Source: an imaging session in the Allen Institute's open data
# A drinking cell in charge of the spout: motor cortex in a task that could be won without it

One neuron in this mouse's motor cortex was wired to a water spout. The brighter its calcium signal, the faster the spout slid towards the mouth. The mouse was rewarded on all 67 trials that it completed, which looks like mastery. Yet over those twelve minutes the neuron's fluorescence fell by 40%, the second largest fall among 177 cells. By the end, the spout was being carried mostly by measurement noise.

With reward almost guaranteed, the session shows what this patch of cortex does when little is asked of it. Its activity is organised around the mouth. A few cells ramp up ahead of the first lick. A larger group, which includes the controlling neuron, peaks while the mouse drinks. A third group falls quiet at that moment, and a fourth at first prefers licking that brings no water. These groups drift in different directions, starting minutes before the mouse stops licking promptly.

## The system and the experiment

The upper layers of motor cortex combine touch, signals about the body's own movements and input from the thalamus, and pass the result to deeper output neurons. They also change with practice. A brain–computer interface tests this flexibility directly, because the experimenter decides which cell matters. In the published version of this task, mice raised the response of that "conditioned neuron" about 2.2-fold within 40 trials, while most neighbours changed little (Daie and colleagues, bioRxiv preprint, 2026; 78 sessions in 10 mice).

Here a water-restricted, head-fixed male, seven months old, was imaged with a two-photon microscope at 58 frames per second. The plane lay 112 µm deep in primary motor cortex, near the top of layer 2/3. The mouse carried a Cas9 transgene and had received brain injections, but their contents are not recorded. The indicator and the types of the labelled cells are therefore unknown, and nothing here can be attributed to gene editing. The experimenter's note reads "dense expression, no learning".

On each trial the spout withdrew and a tone sounded. Whenever the conditioned neuron's fluorescence exceeded a threshold, the spout advanced. If it arrived within ten seconds, the next lick released water. The next trial could not start until the neuron had dropped below threshold. Two minutes of rest were recorded before the task and three after it. Licks were registered only when the tongue touched the spout, and no pupil or body measurements were available.

Below, "early" means trials 2–31 and "late" means trials 55–67. Response sizes are changes from just before the trial, as a percentage of the cell's average fluorescence.

## 1. The conditioned neuron faded, and the rewards kept coming

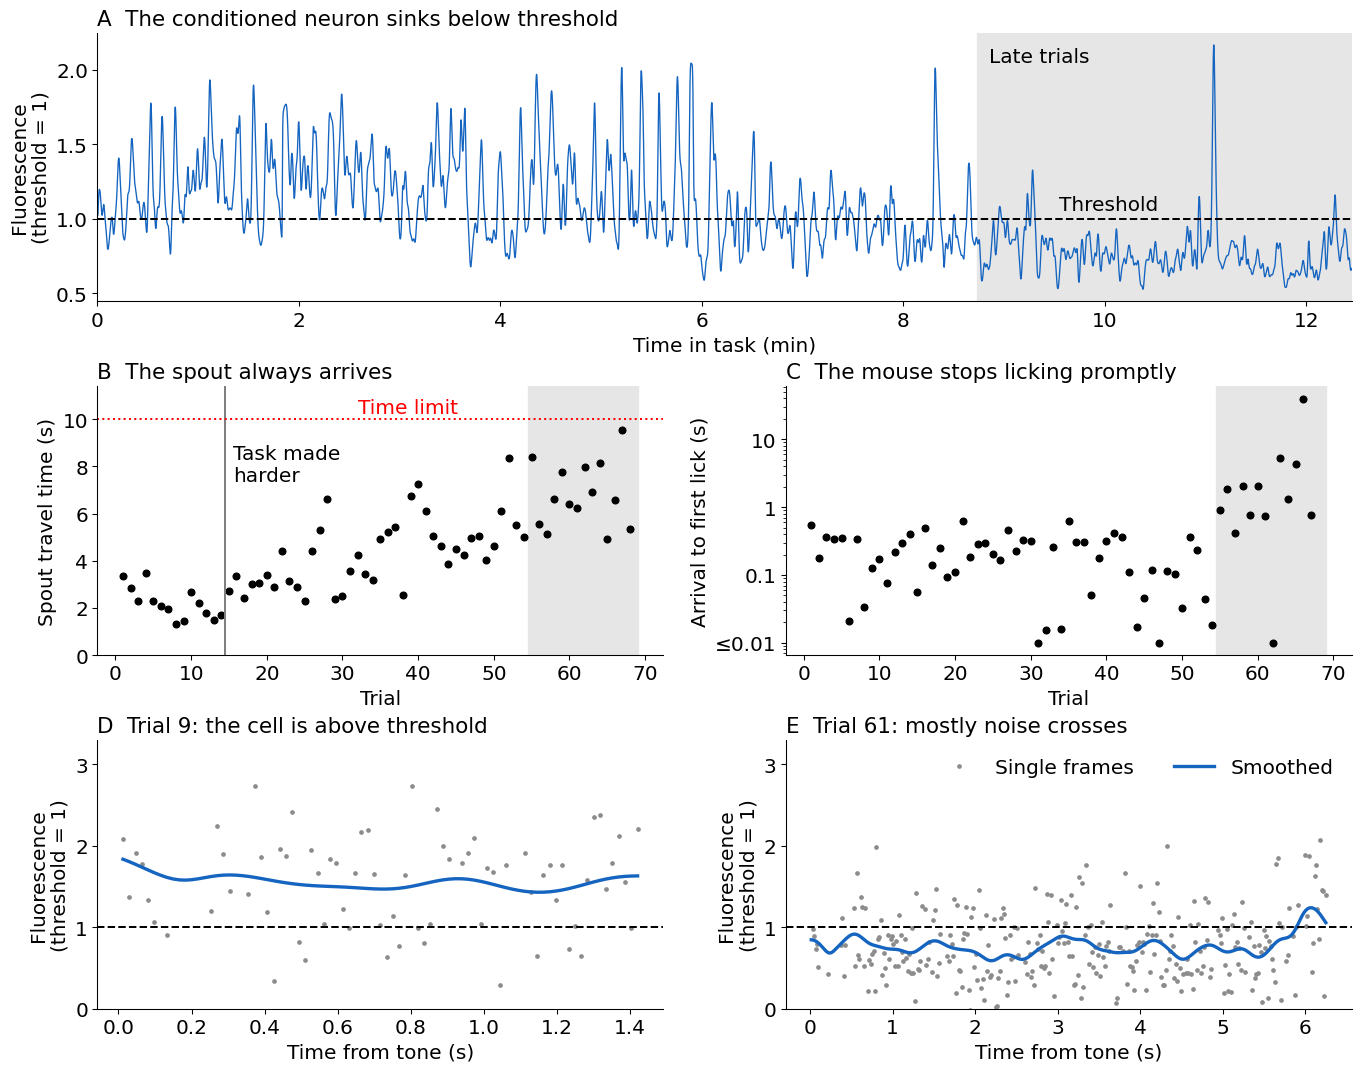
The session began promisingly. The spout's median travel time fell from 3.1 s in the first four trials to 1.7 s in trials 8–14. Between those two stretches the conditioned neuron brightened by 27% during approaches, more than any other cell. This could be the start of learning, but it rests on few trials, and the neuron's trial-by-trial trend was not significant (p = 0.14).

From trial 15 the task was made harder: the same excess over threshold now produced about half the command. The neuron did not compensate. It held its level for a few minutes and then sank (panel A). Median travel time grew to 3.2 s in trials 15–34, 5.0 s in trials 35–54 and 6.6 s in the late trials (panel B).

From the first 20 trials to the late ones, the neuron lost 40% of its fluorescence, against 9% for the median cell. Up to about half of that loss may be optical, since its resting brightness was 21% lower after the task than before. The remainder probably reflects a return towards resting activity: the cell began 39% above the preceding rest and ended only 9% above the following one. It was neither dead nor out of view, because on trial 65 it produced a transient nearly as bright as its early ones.

The spout kept arriving because single frames were noisy, scattering by about half the cell's mean brightness, and single frames could trigger the controller. Upward errors moved the spout forward, while downward errors never moved it back. During late approaches, 27% of frames crossed threshold, but the signal smoothed over a few tenths of a second did so only 6% of the time (panel E). By this comparison, fast noise supplied about a third of the above-threshold drive in the first 14 trials and nearly nine-tenths of it late. The late drive was only 59% of what the same cell had produced at rest before the task, and it still sufficed.

This offers a possible reason for the lack of lasting learning. Reinforcement needs outcomes that depend on what the brain did. Here more activity bought earlier water, but no activity pattern ever lost it, and activity that lingered after a reward delayed the next trial by up to 8 s. One session cannot prove that this was the cause.

## 2. Licking modulates half the cells, in both directions

The population responded more as each trial went on. The withdrawal of the spout and the tone excited 17 cells and suppressed one. In the last second of the approach, 27 were excited and 11 suppressed. In the second after the rewarded lick, 52 were excited (29%) and 40 suppressed (23%), each judged against time-shifted copies of its own activity.

The lick pattern was highly repeatable, with a correlation of 0.93 across cells between odd and even trials. It did not come from the neuropil, the mesh of fibres whose glow surrounds each cell. With no correction for that glow, 96 cells responded, and with full correction, 93. The start-of-trial count instead fell from 55 to 13 cells, so much of that response belongs to the surrounding fibres.

Most lick responses were small, with medians of +14% and −11%, although the largest reached +87%. Large calcium transients were concentrated in a few cells. The most active tenth produced 59% of the 914 transients that stood clearly above noise, and 71 cells produced none. A typical transient lasted about 1.4 s at half height. The recording was dim, so the quiet cells need not have been silent.

Suppression was nearly as common as excitation. Unless the tissue moves, a dip implies that the cell was active beforehand, so many cells may fire steadily between rewards and pause for drinking. Local inhibition or a withdrawal of excitation could each produce that pause.

## 3. The conditioned neuron belongs to a group that peaks too late to help

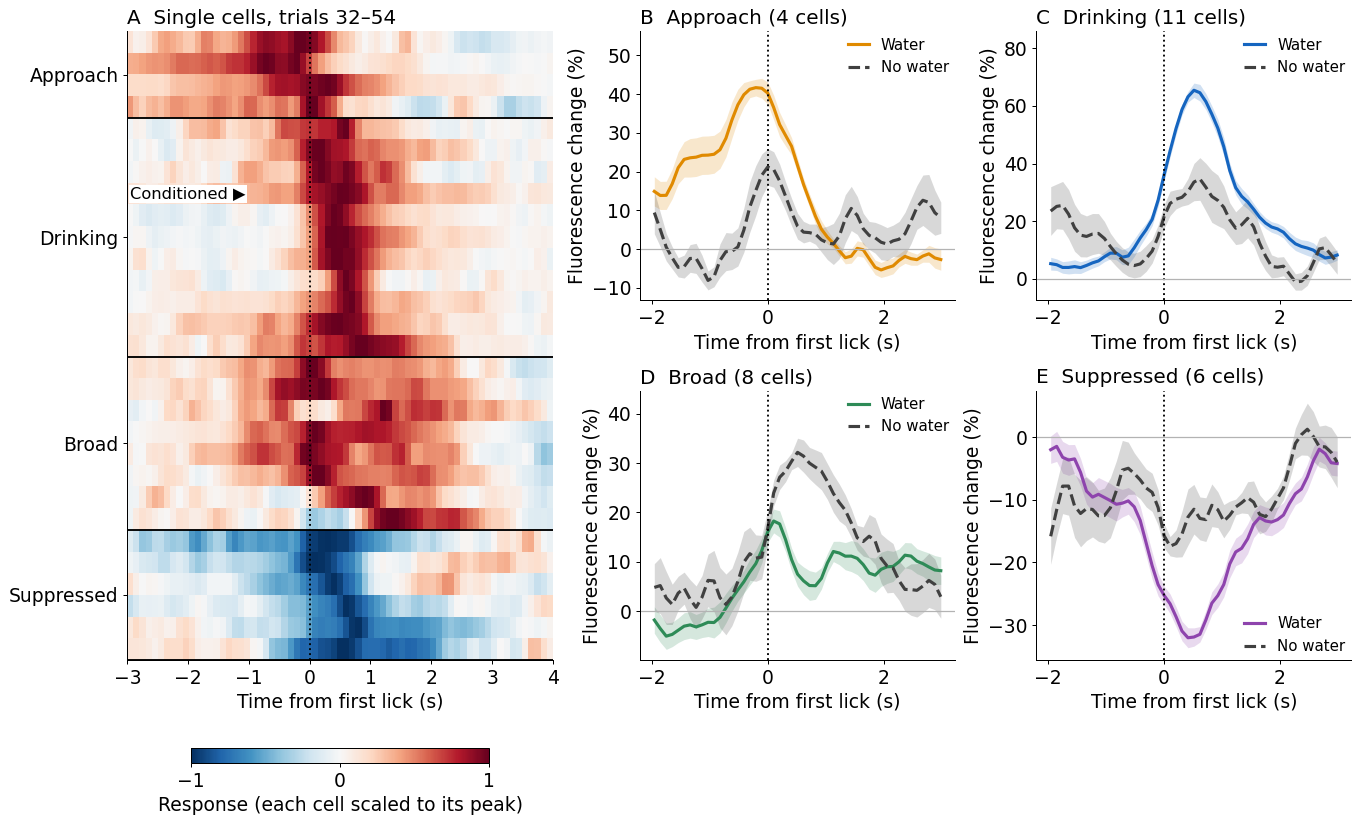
In 30 cells, task events predicted more than 5% of the activity on held-out trials. Twenty-nine of them fell into four groups, according to how they fluctuated together in the first 31 trials. Panel A shows the same cells on the following trials. The groups are convenient divisions, and their borders are soft.

Four **approach cells** responded at the start of the trial and rose again as the first lick drew near. They passed half their peak about 1.5 s before it, peaked at +44% just before contact, and returned to baseline about a second later. Eleven **drinking cells** were halfway up at contact, peaked at +65% half a second later, and fell to half by 1.1 s. Six **suppressed cells** dipped by 33% at the drinking cells' peak. Eight **broad cells** had a lower, longer response, lasting from just before contact to 2.5 s after it. Among these 23 excited cells, the order of peaks repeated between odd and even trials (r = 0.90).

The conditioned neuron was a drinking cell. It did rise before the spout arrived, by 21%, but some rise is guaranteed, because its own signal brings the spout. Its peak came 0.6 s after arrival, when it could no longer earn anything. On 44 of the first 54 trials it was brighter in the second after arrival than in the second before. The slow decay of calcium signals contributes to this lag, but the approach cells were already falling by then.

The neuron therefore seems to have followed the same mouth-related input as its partners. A plausible guess is that an approaching spout prompted the mouse to prepare to lick, which excited the neuron and sped the spout.

## 4. Rewarded and dry licking favour different groups

Early in the session the mouse sometimes returned to the spout, two to eight seconds after a reward, and licked again with no new water. Ten such bouts had at least three contacts. They averaged 5.1 contacts in the first second, against 3.6 for rewarded bouts, so a cell that simply counted contacts should have preferred them.

The drinking cells did the opposite (panels B–E above; shading shows standard errors). They rose by 58% in the first second with water and by 30% without it. All eleven preferred water, including the conditioned neuron, at 46% against 18%. The suppressed cells likewise dipped further with water, by 29% against 13%.

The broad cells reversed the preference, rising by 10% with water and 29% without. Each group's difference held for at least nine of the ten dry bouts, compared with the rewarded bout of the same trial. The broad cells began to rise in the same way in both kinds of bout. With water, the rise was cut short about 0.2 s after contact, leaving a notch while the drinking cells were at their peak. Without water, it continued.

Reward responses are known in mouse motor cortex, and they differ between pyramidal cells and classes of inhibitory neuron (a 2022 eLife study, PMC8856656). The notch would fit inhibition recruited by water. However, the drinking and suppressed cells already differed between the two kinds of bout at first contact, before water could act. Swallowing also differs from probing an empty spout, and dry bouts always came after rewarded ones. The distinction may concern movement or expectation as much as reward.

## 5. Over the session, drinking responses halve and broad responses grow

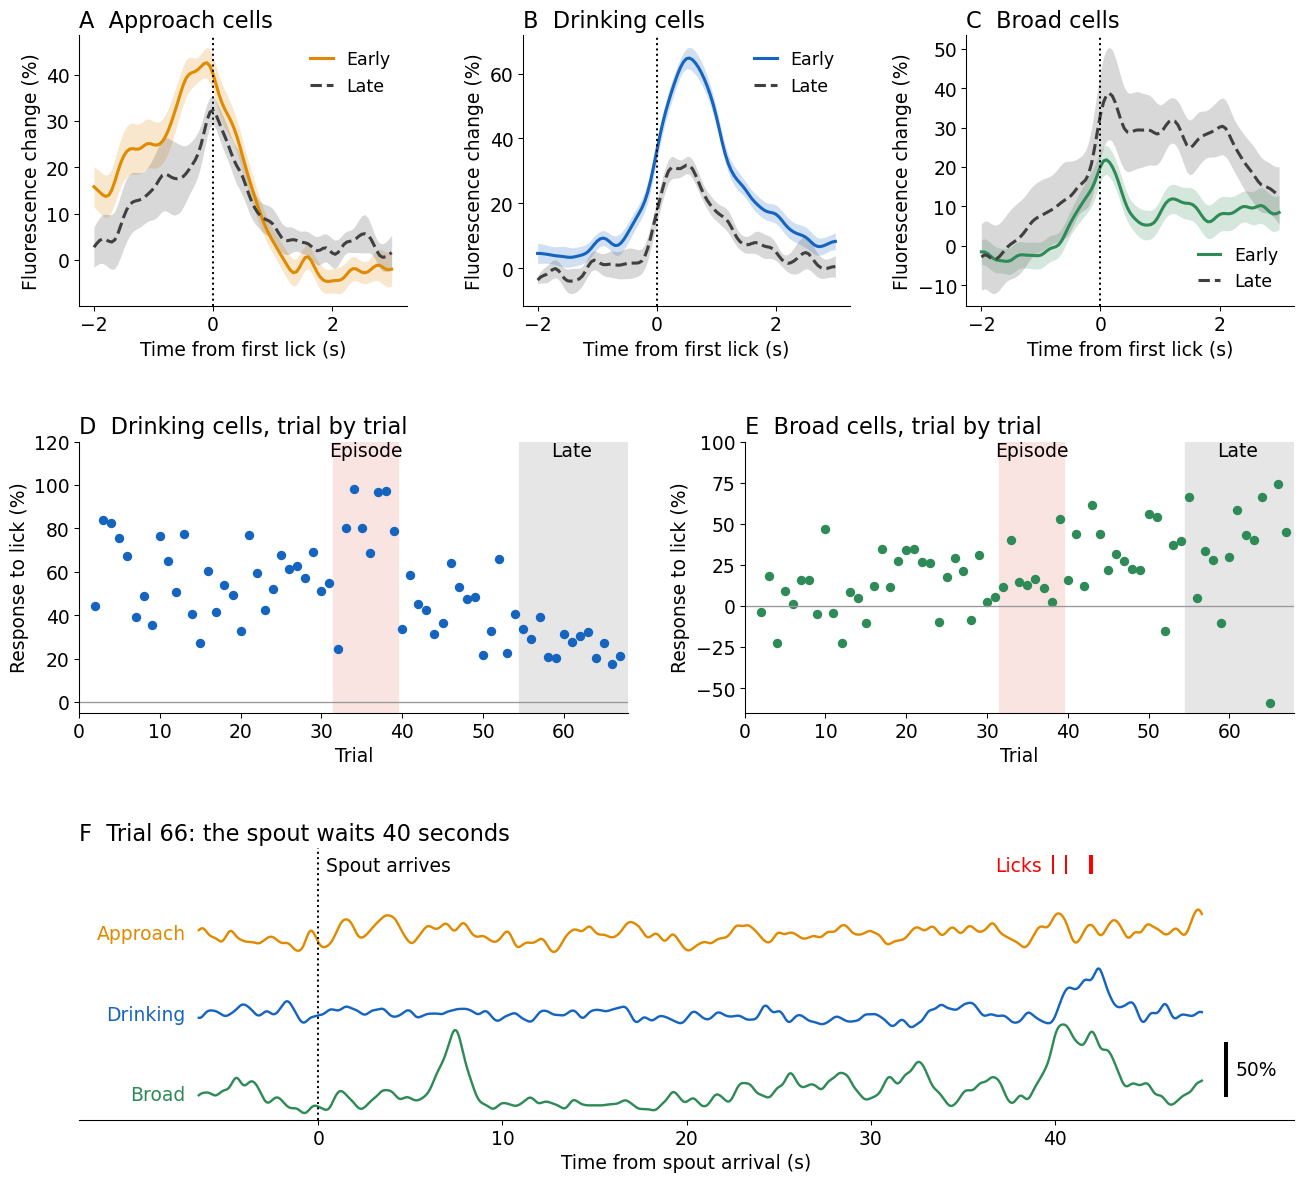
For 54 trials the mouse licked a median of 0.19 s after the spout arrived, and never later than about 0.6 s. From trial 55 the delay jumped to a median of 1.3 s. On one trial the mouse let the spout wait for 40 s.

These delays separate the spout's arrival from the act of drinking. On the 11 trials with delays above 0.7 s, the drinking cells did nothing at arrival (0%) and rose by 29% at the lick. The lick response was the larger on all 11. Through the 40 s wait they stayed flat until the mouse licked (panel F).

The approach cells' peak also went with the lick. On the seven trials with delays above a second, they averaged 0% at arrival and 25% around the lick. They also rose by 22% as dry bouts began, with the spout standing still. They probably reflect preparing or starting a lick more than the spout's nearness.

The drinking response shrank from 58% early to 43% in trials 40–54 and 27% late, interrupted by a surge during the episode described in section 7 (panels B and D). Fewer contacts do not explain this, since early bouts with a matching number still gave 53%. The approach cells' peak fell less, from 42% to 32% (panel A), but their start-of-trial response fell from 20% to 6%. That of the neuropil did not fall (3% early, 5% late), so some signal that a trial had begun was apparently still reaching the area.

The broad cells went the other way, from about 10% early to about 30% in trials 40–54 and late (panels C and E). They both climbed higher during drinking and sank lower between rewards. Drinking and broad cells were therefore changing minutes before the licking slowed. A shift of focus may contribute, because resting brightness fell by 20% in the drinking cells and only 2% in the broad cells, but that would explain less than half of the drinking cells' loss.

Growing satiety is the simplest explanation, although lower arousal or discouragement by the slower spout would also fit. Transitions between engaged and disengaged performance are known to track arousal and uninstructed movement in mice (a 2024 Cell Reports study, PMC11016285).

## 6. At rest the broad cells keep fluctuating together, while the drinking cells fall quiet

Most pairs of cells shared little. The mean correlation was 0.02, a figure that measurement noise pushes down. The strongest shared pattern held 8% of the variance, against 1% by chance, and its four leading contributors were all broad cells.

The broad cells did not need the task to act together. Their mean pairwise correlation was 0.45 during the task, 0.32 in the rest before it and 0.33 in the rest after it. They also flared once during the 40 s wait, with no lick registered.

The drinking cells' correlation fell from 0.36 in the task to 0.11 before it and 0.06 after it. Much of that drop arises because quiet, dim cells show mostly noise. With noise discounted, the values were 0.56, 0.48 and 0.23, and several drinking cells still joined the same rare bursts at rest. The strong opposition between the drinking and suppressed groups, −0.65 in the task, was barely visible at rest (−0.16 and −0.10).

Drinking and broad cells seem to receive different kinds of input. The drinking cells are recruited by occasional events, and twelve minutes of repeated coactivity left them no more correlated at rest. The broad cells follow something that fluctuates all the time, perhaps arousal or small movements of the face and body. Such fluctuations would also suit inhibitory neurons that pool local activity, but no marker was available to test that.

## 7. A nearly silent ensemble erupts for 79 seconds

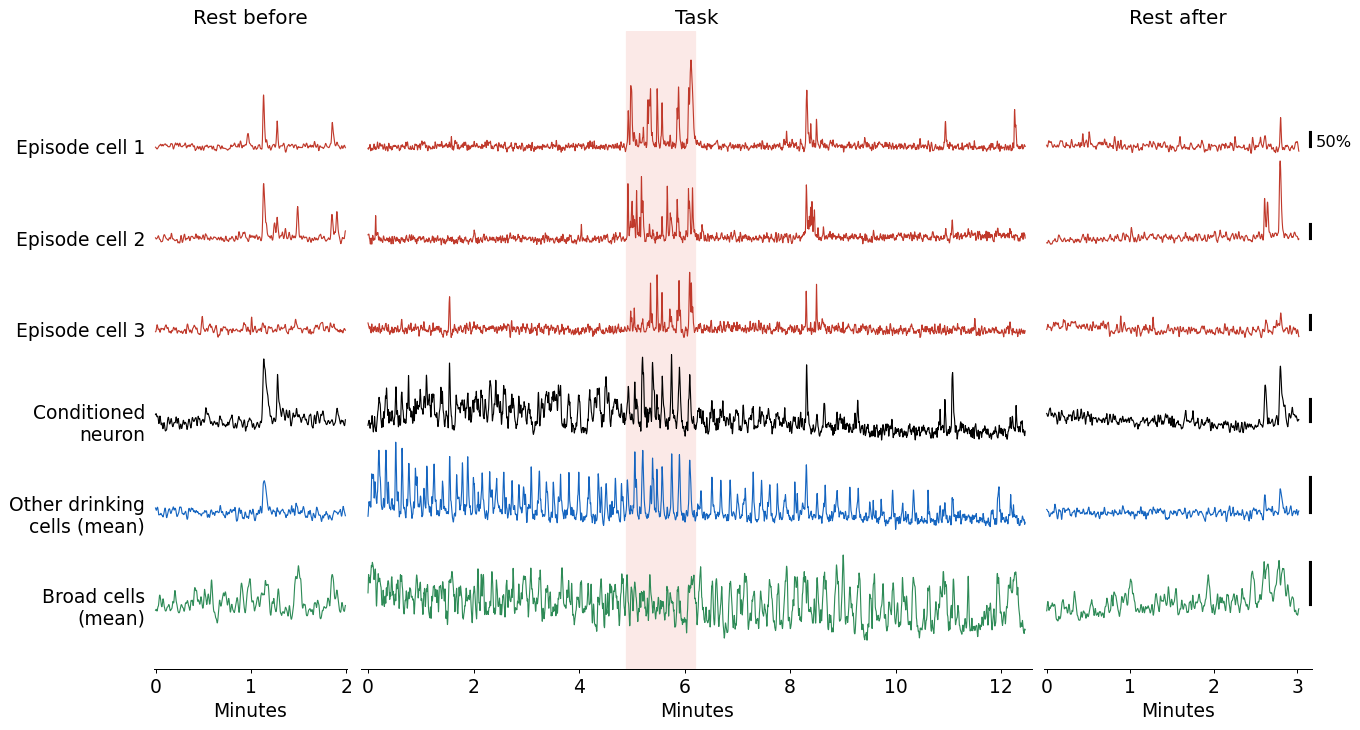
Three other cells produced just three large transients between them in the first five minutes of the task. Then, in a stretch of 79 s, they produced 36. That is two-thirds of their total in 11% of the task. At their peaks they were 3.5 to 4.5 times as bright as usual. They fell silent again and returned in a shorter episode two minutes later. Their bursts occurred at all stages of the trial and often at different moments in each cell, which argues against a simple jolt of the image.

Six of the conditioned neuron's ten largest transients fell within the long episode. Most of its group surged too: the drinking response was 78%, against 60% in the eight trials before and 46% in the eight after.

The episode was picked out by eye, so the rest periods provide the independent test. In both, the conditioned neuron was the cell most strongly correlated with this trio, at 0.57, whereas time-shifted traces never exceeded 0.29. Another drinking cell and an approach cell came close, at 0.50 or more. This rests on only about two bursts per rest period, but it suggests that the trio was tied to the licking-related cells before the task began.

The episodes may mark an occasional behaviour, such as grooming or a shift of posture. Whatever it was, it did not speed the spout. The neuron's biggest bursts still came around the time of drinking, and the spout took 4.6 s to arrive during the episode, against 3.2 s in the eight trials before and 4.8 s in the eight after.

## What this session says about the circuit

The measurements show a superficial motor cortex population that marks the lead-up to a lick and the drinking that follows with different cells. Its response differs between rewarded and dry licking, and changes as the session progresses. The conditioned neuron shared in both the drinking activity and a rare spontaneous pattern, and it never became a dedicated controller.

The main rival explanation is movement of the brain during licking, which can brighten some cells and dim others. The staggered peaks and the weaker drinking-cell responses to busier dry bouts argue against it as the whole story. Still, a faint lick-locked flicker was detectable, and 14% of the image patches rejected as cells also responded to licks, against 52% of accepted cells. The smallest responses, especially the dips, deserve caution.

The wider lesson is an inference from one mouse on one day. A neuron chosen for an interface may already have inputs that tie it to drinking, movement and motivation. Unless reward really depends on changing its activity, those inputs may keep control of it, however good the success rate looks.

